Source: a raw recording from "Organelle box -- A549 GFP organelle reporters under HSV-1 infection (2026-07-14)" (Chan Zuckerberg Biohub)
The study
Live A549 human lung adenocarcinoma cells, each well carrying one GFP-tagged organelle marker, are left uninfected or given mCherry-tagged herpes simplex virus 1 (HSV-1) at MOI 3 and imaged on a spinning-disk confocal.

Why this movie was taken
It is one field of well D4 (virus added), from a collection comparing organelle reporters with and without infection; this marker has 32 infected fields (wells C4, D4) and 18 uninfected fields (A4, B4). Nobody chose it for what it shows, so it may be uneventful. Top left: GFP-MAP1LC3B, a marker for autophagosomes (maximum projection, which may not span the whole cell depth). Top right: label-free phase, one plane. Bottom left: viral mCherry, which fills infected cells, one plane. Bottom right: Hoechst (DNA), one plane. Six frames at 0, 3, 6, 9, 12 and 15 h after virus addition; 0.351 µm per pixel. Cells can move, divide or detach unseen between frames. Fluorescence is reduced in size and shown at gamma 0.7 with fixed contrast; the brightest parts can saturate. Bleaching, drift and focus are uncorrected.

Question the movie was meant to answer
Do the MAP1LC3B signal, cell shape, nuclear DNA stain and viral mCherry change over 15 h after virus addition, and if so, when and in which cells?

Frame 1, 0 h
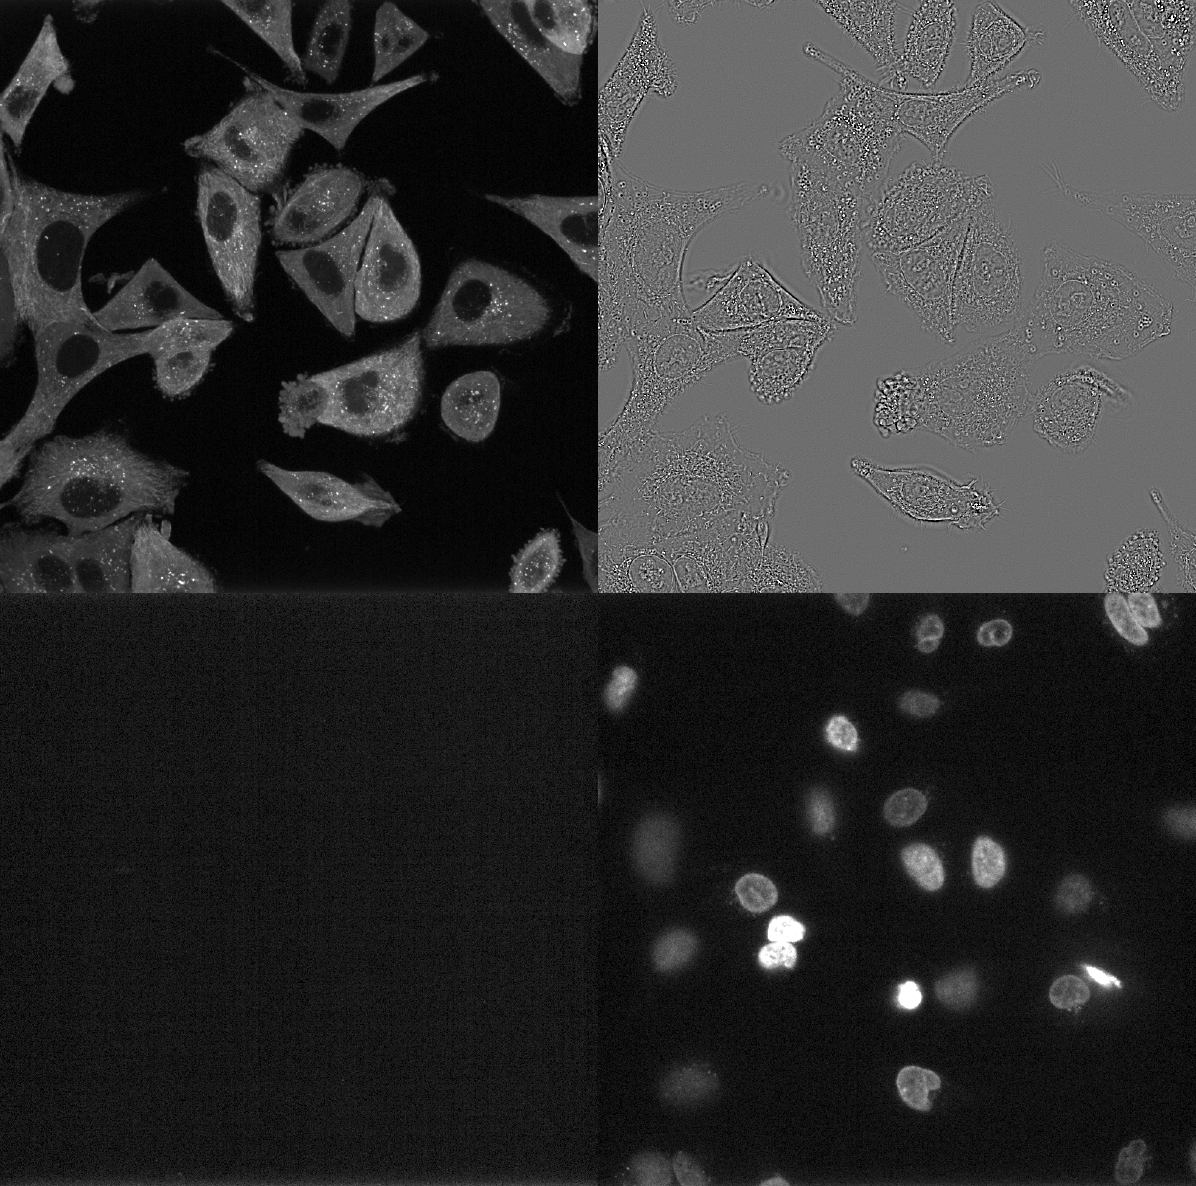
These A549 lung carcinoma cells are running basal autophagy, the pathway that HSV-1 is about to meet. GFP-MAP1LC3B exists as a soluble cytosolic pool and a lipidated form anchored in autophagosome membranes. These membranes enclose cargo and fuse with lysosomes, where the acid quenches GFP, so a puncta count reflects formation minus clearance. Here most cells hold LC3B diffusely, with nuclei mostly darker than cytoplasm and a scatter of puncta, often near the nucleus; tag aggregates could also contribute some.

From other work, HSV-1 delivers its genome to the nucleus, expresses genes in a cascade, and restrains autophagy, notably when ICP34.5 binds Beclin 1, while also remodelling chromatin and rounding cells. Viral mCherry should therefore report viral gene expression, not entry, and its absence now fits time zero, when even cells with bound virus would have made no detectable reporter.

The cells are mostly spread, polygonal or spindle-shaped, and loosely clustered. A few were already in trouble: a blebbed body beside a spread cell holds compact, intensely Hoechst-stained DNA, and a bright sliver lies against a rounded cell, probably dying cells or debris. This damage predates any viral expression. Fainter, blurred nuclei probably lie outside the single Hoechst plane, so brightness alone cannot rank their chromatin.

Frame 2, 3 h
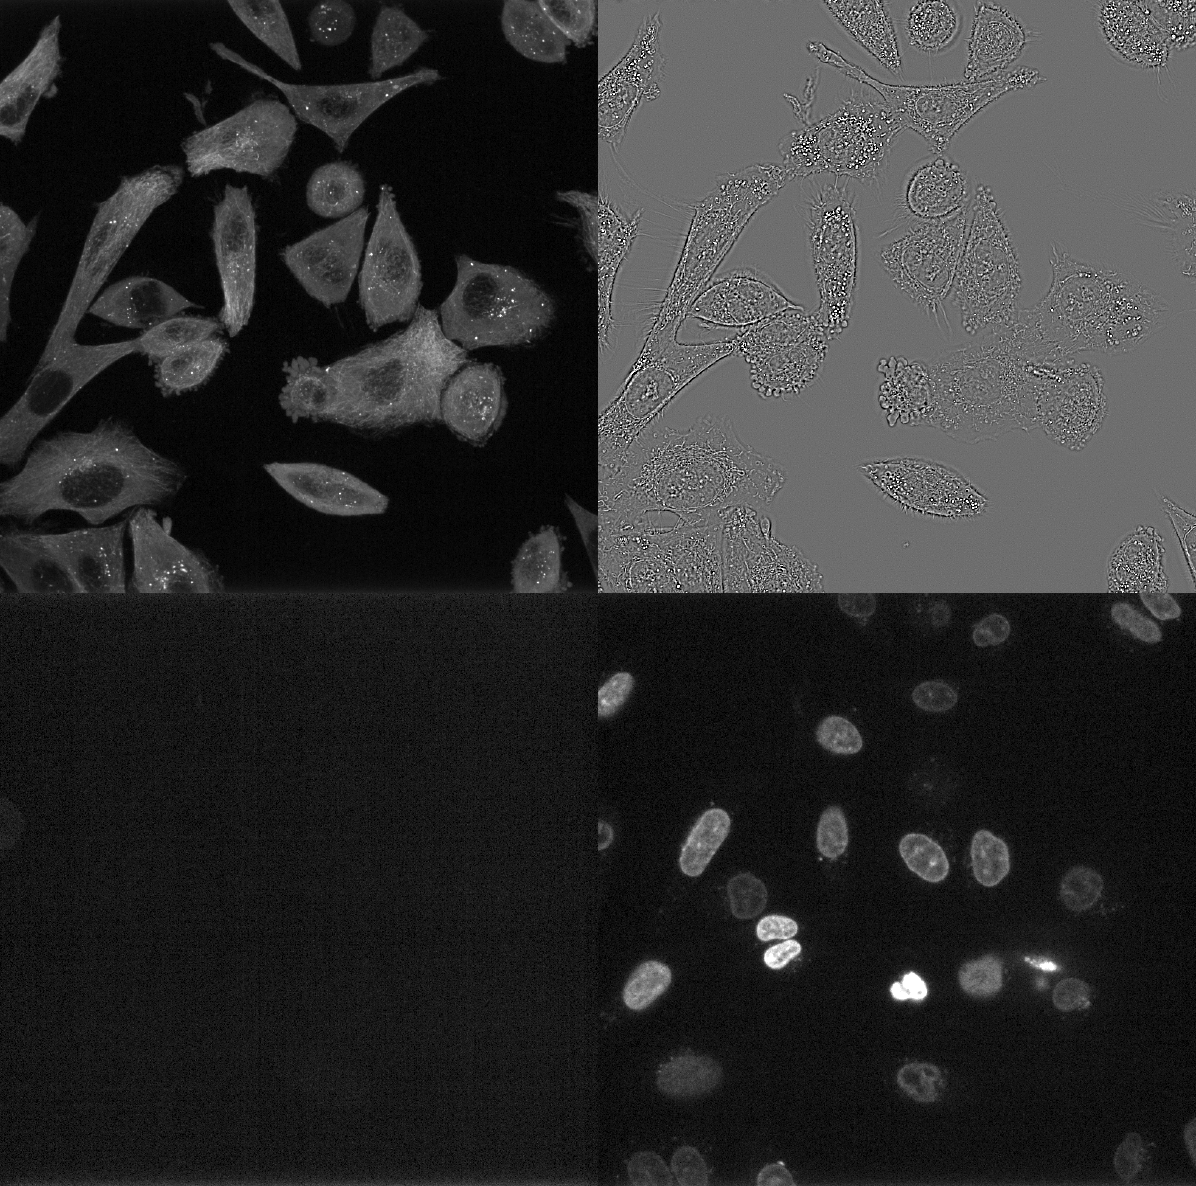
HSV-1 has probably begun expressing its genes in at least two cells: the cell at the left margin now shows faint mCherry over and around its nucleus, and the lone spindle cell shows a still fainter trace. The spindle cell's Hoechst is already drawn into strands around dark patches, as early replication compartments could produce. The rest show none above background, which doesn't exclude entry or expression too low to detect.

Autophagy looks quieter in many cells, with about a third fewer bright LC3B puncta across the field, while several cells keep perinuclear clusters. Uninfected fields also lose puncta density over these hours, so recovery from handling is at least as likely as ICP34.5 restraint; a shift in focus could contribute. Diffuse LC3B hardly dims, so bleaching is a poor explanation. The fine fibrous LC3B pattern may reflect its known microtubule binding. Some nuclei contrast less with cytoplasm, perhaps from LC3B redistribution or cell material overlapping in projection.

Two cells without detectable mCherry have rounded up, and their Hoechst is very faint, probably out of plane, so early cytopathic effect, mitosis and stress remain unresolved. A broadly spread cell has become a narrow spindle. The blebbed cell's compact DNA now looks lobed, consistent with apoptotic fragmentation, in a cell damaged before viral expression.

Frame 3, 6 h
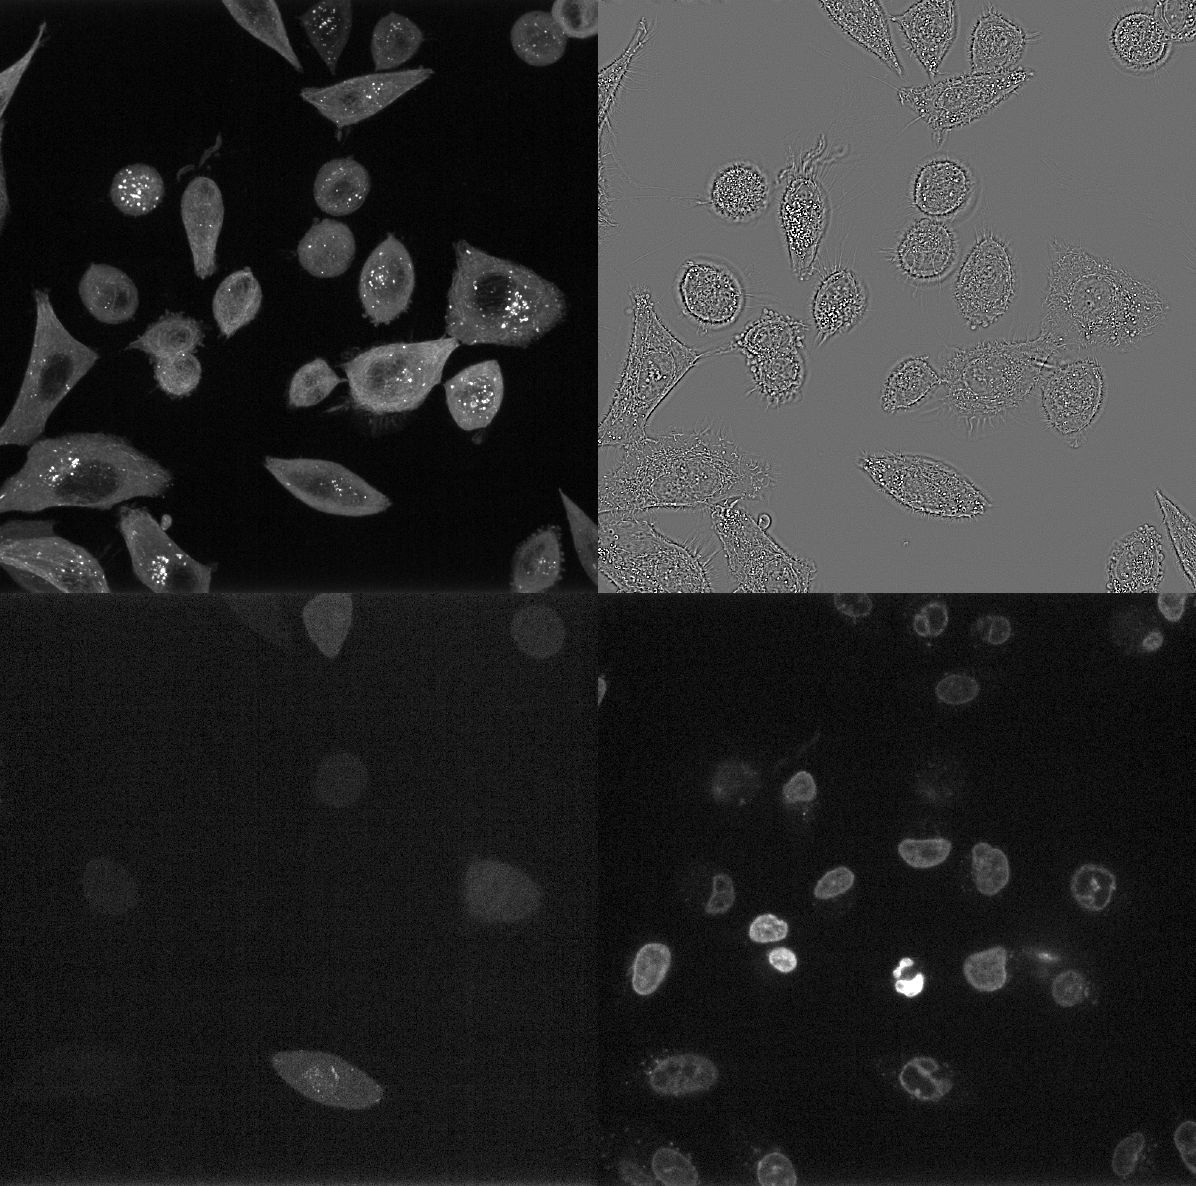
HSV-1 gene expression is now spreading asynchronously: about eight cells show mCherry, strongest in the spindle cell, with bright specks over its nucleus, and barely in the flat lower-left cell. The left-margin cell that was positive at 3 h is no longer in the field. In the spindle cell and the broadly spread cell at the right, Hoechst-stained chromatin outlines the nuclear rim and inner strands around dark spaces. This fits viral replication compartments displacing host chromatin, and in the spindle cell it extends the pattern seen with the first trace of mCherry at 3 h.

LC3B puncta have grown brighter in many cells, with and without detectable mCherry: the brightest ones roughly double while the total hardly changes, so the existing autophagic structures probably hold more LC3B. More autophagosome formation or slower lysosomal clearance could explain this. Rounding concentrates signal in projection, but clusters in flat cells brightened too.

Cells are also retracting widely, some trailing thin fibres, and together cover about a quarter less area than at 3 h. Uninfected fields keep spreading over the same hours, so exposure to virus probably drives the retraction, even in cells still without reporter. A cell that appears to have stayed round since 3 h now shows mCherry, favouring early cytopathic effect over ordinary mitosis. The dying cell has lost its blebs but keeps fragmented DNA.

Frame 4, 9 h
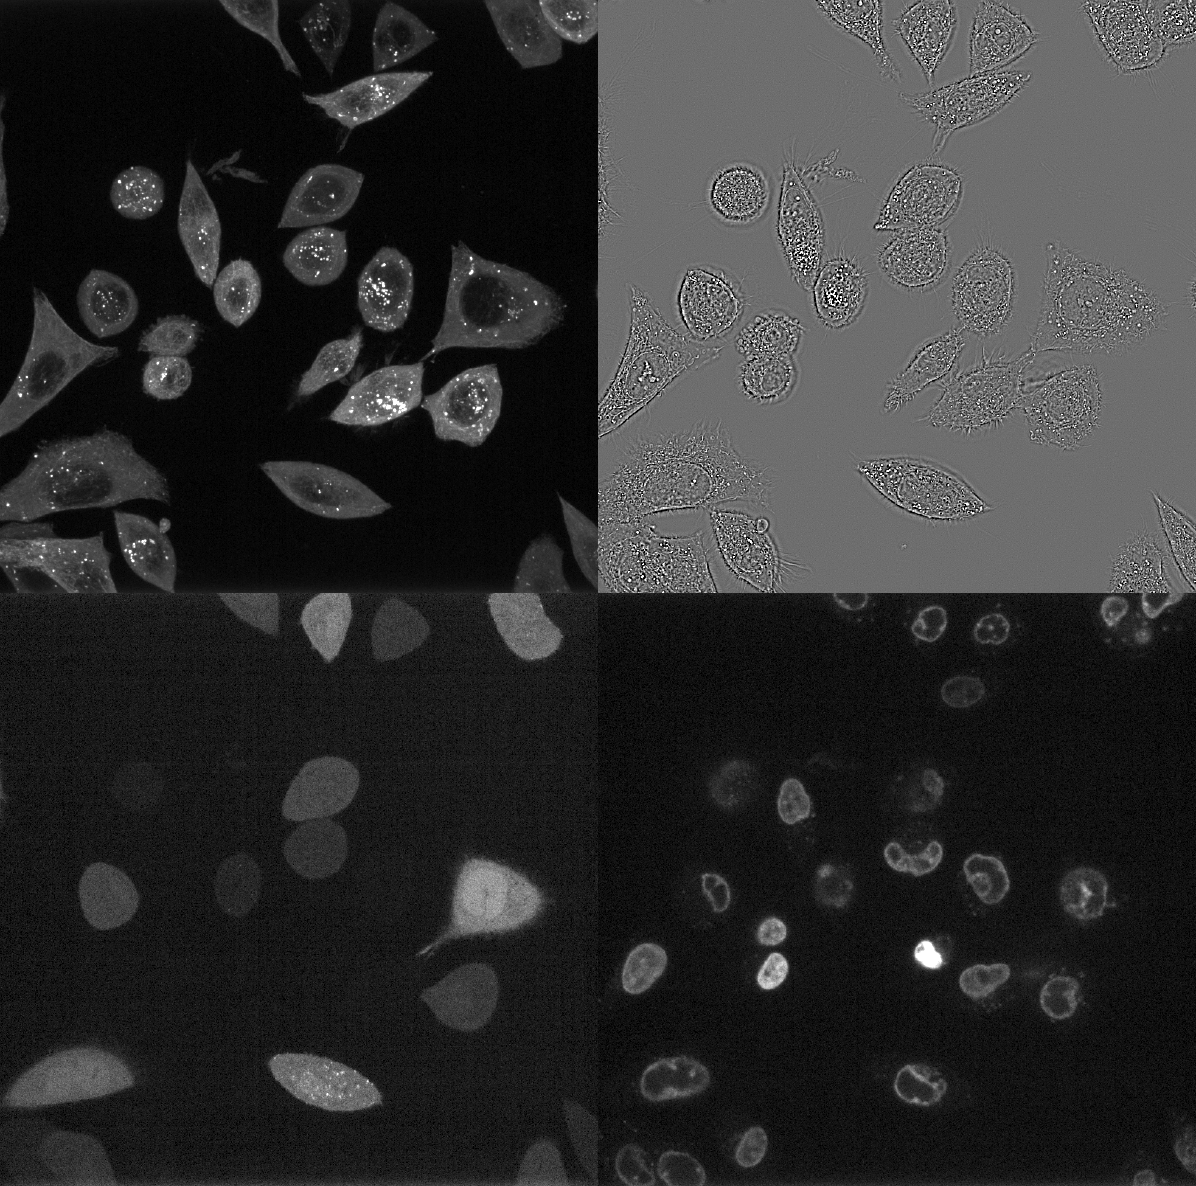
HSV-1 gene expression has moved from a few cells to most of this field: about 18 cells now show clear mCherry, against eight at 6 h. The broadly spread cell on the right has overtaken the spindle cell. Its mCherry fills the nucleus as well as the cytoplasm, with a thin gap that probably marks condensed chromatin.

More nuclei show rim-bound chromatin around dark spaces, as expected if replication compartments are growing; uninfected nuclei in sister fields show this only rarely. One such cell is LC3B-rich with little or no mCherry, so infection can probably remodel chromatin before the reporter becomes obvious. Smooth nuclei persist in the mCherry-negative triangular cell and the doublet.

LC3B responses are diverging: the right-hand spread cell and the flat lower-left cell have lost much of their bright puncta clusters, whereas several weakly positive or negative cells gained puncta. Late viral restraint of autophagy is possible, but faster clearance would look similar.

Several rounded, mCherry-positive cells have become angular or elongated again, so that rounding was at least partly reversible. The dying cell has also changed course: it has drawn out into a spindle with a few LC3B puncta and no mCherry, while its DNA remains a compact, intensely stained mass. An orderly apoptosis would not be expected to respread, so that label is now less secure.

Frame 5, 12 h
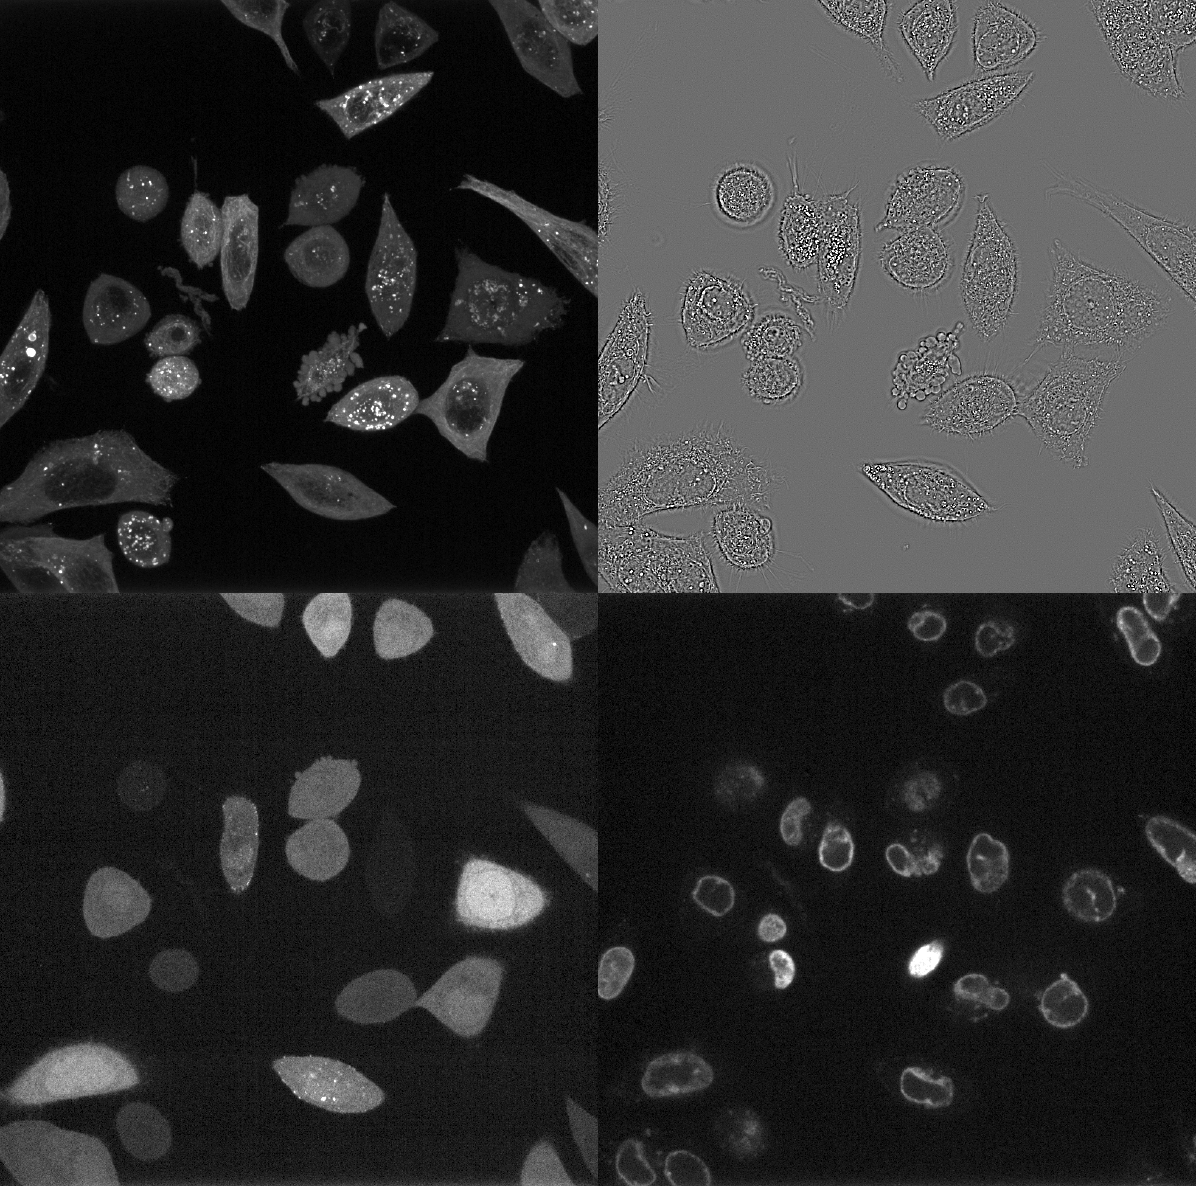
HSV-1 expression is deepening in cells already positive and reaching stragglers. The right-hand spread cell is now brightest, while weak mCherry has appeared in the lower doublet cell, the LC3B-rich central cell and the rounding lower-left cell. The lower doublet cell's once smooth nucleus is now lopsided, with a dark pocket, while its total Hoechst signal is less than half that at 0 h, so chromatin displacement fits better than condensation. The LC3B-rich upper cell shows rim-bound chromatin without clear mCherry; the triangular cell keeps a smooth nucleus and no reporter.

The densest bright LC3B puncta mostly sit in weakly positive or negative cells, while brighter cells have few: across the field, puncta density falls as mCherry rises. This suggests that autophagic load falls as expression advances, though cells expressing strongly could differ in other ways. In the right-hand cell, cytoplasmic LC3B has dimmed by nearly half while the nuclear region has brightened to match it, and irregular puncta now overlie the nucleus in place of the earlier perinuclear cluster. Membrane recruitment is possible, including at the nuclear envelope, where HSV-1 induces LC3B-positive folds in other cells (PMC9655901), but projection cannot place them.

The mCherry-negative dying cell has blebbed again and its DNA is one compact mass, so fragmentation has not visibly progressed.

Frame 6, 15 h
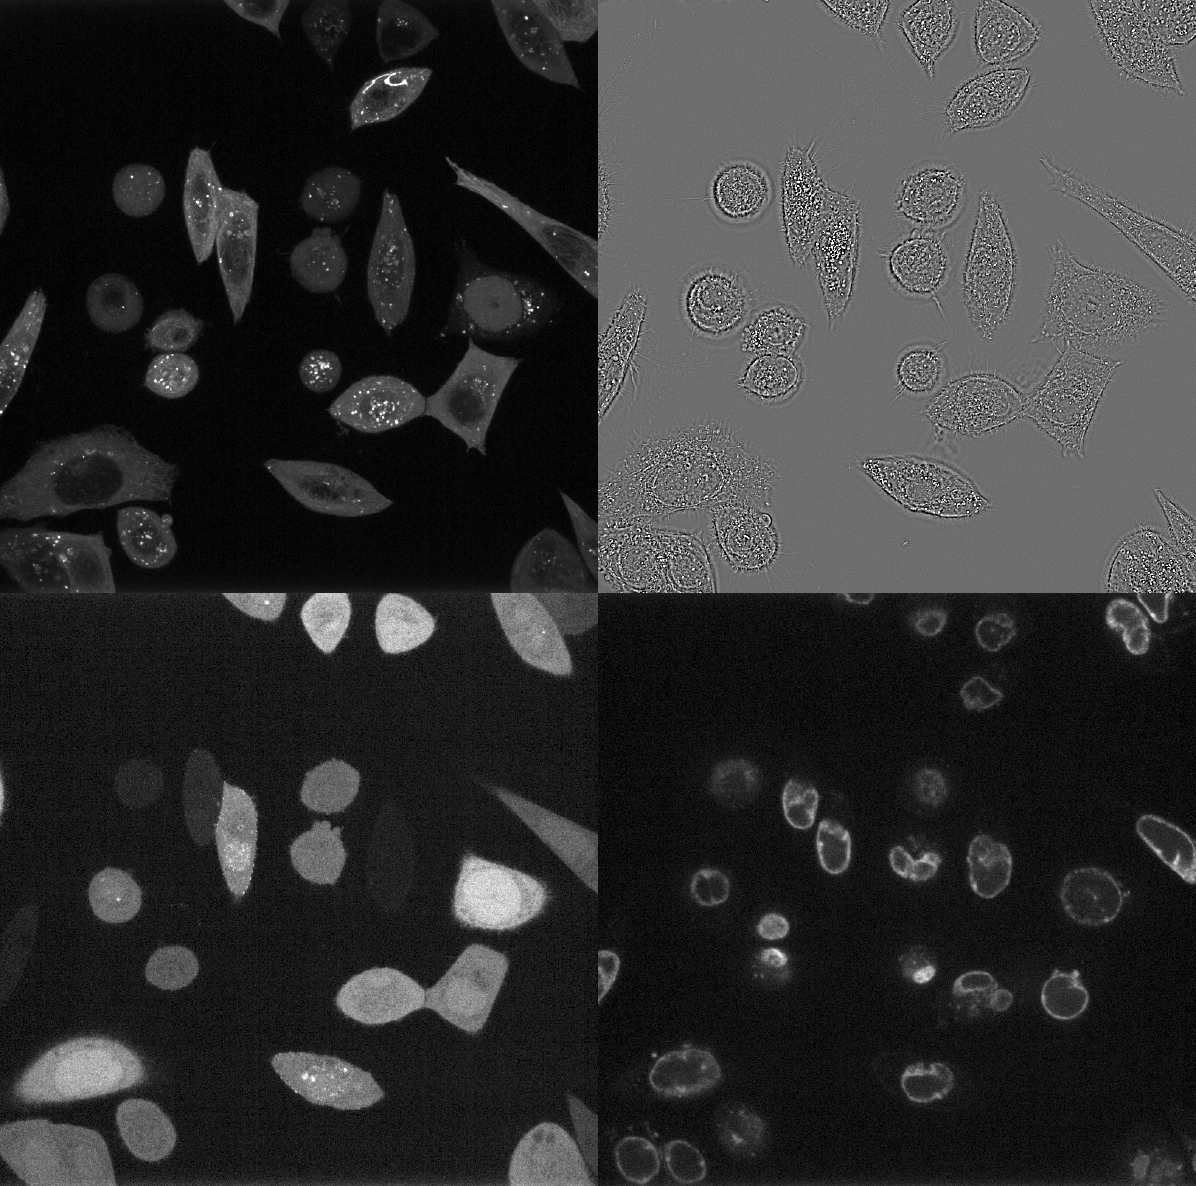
HSV-1 expression is still deepening and recruiting late cells. mCherry rises sharply in the LC3B-rich central cell and becomes detectable in the elongated neighbour of the speckled cell and, faintly, in the formerly triangular cell, whose chromatin now draws toward the rim. Only the upper LC3B-rich cell, the upper doublet cell and the dying cell remain without clear mCherry.

LC3B is now falling across the field: bright puncta are about a third fewer than at 12 h and diffuse signal is lower, in weakly positive as well as strongly positive cells. Uninfected fields stay nearly level, so bleaching alone is unlikely. Brighter mCherry still goes with sparser puncta, although the central cell keeps many as it brightens. Reduced synthesis, faster clearance or leakage could contribute.

In the right-hand spread cell, diffuse LC3B fills the nucleus at least threefold above the cytoplasm and puncta lie mainly around it. Nuclear retention and cytoplasmic loss probably both contribute; mCherry bleed-through is unlikely, since the similarly bright lower-left cell keeps an LC3B-dark nucleus. Its nucleus has widened and chromatin is confined more to the rim, consistent with expanding replication compartments.

The upper LC3B-rich cell has contracted around an angular nucleus and gathered LC3B into a bright curved structure, perhaps clustered autophagosomes, decorated membrane or aggregate.

The lower doublet cell's DNA is a small bright clump in haze, but its total signal has dropped, so focus may explain this as well as condensation. The dying cell has rounded and lost its blebs.

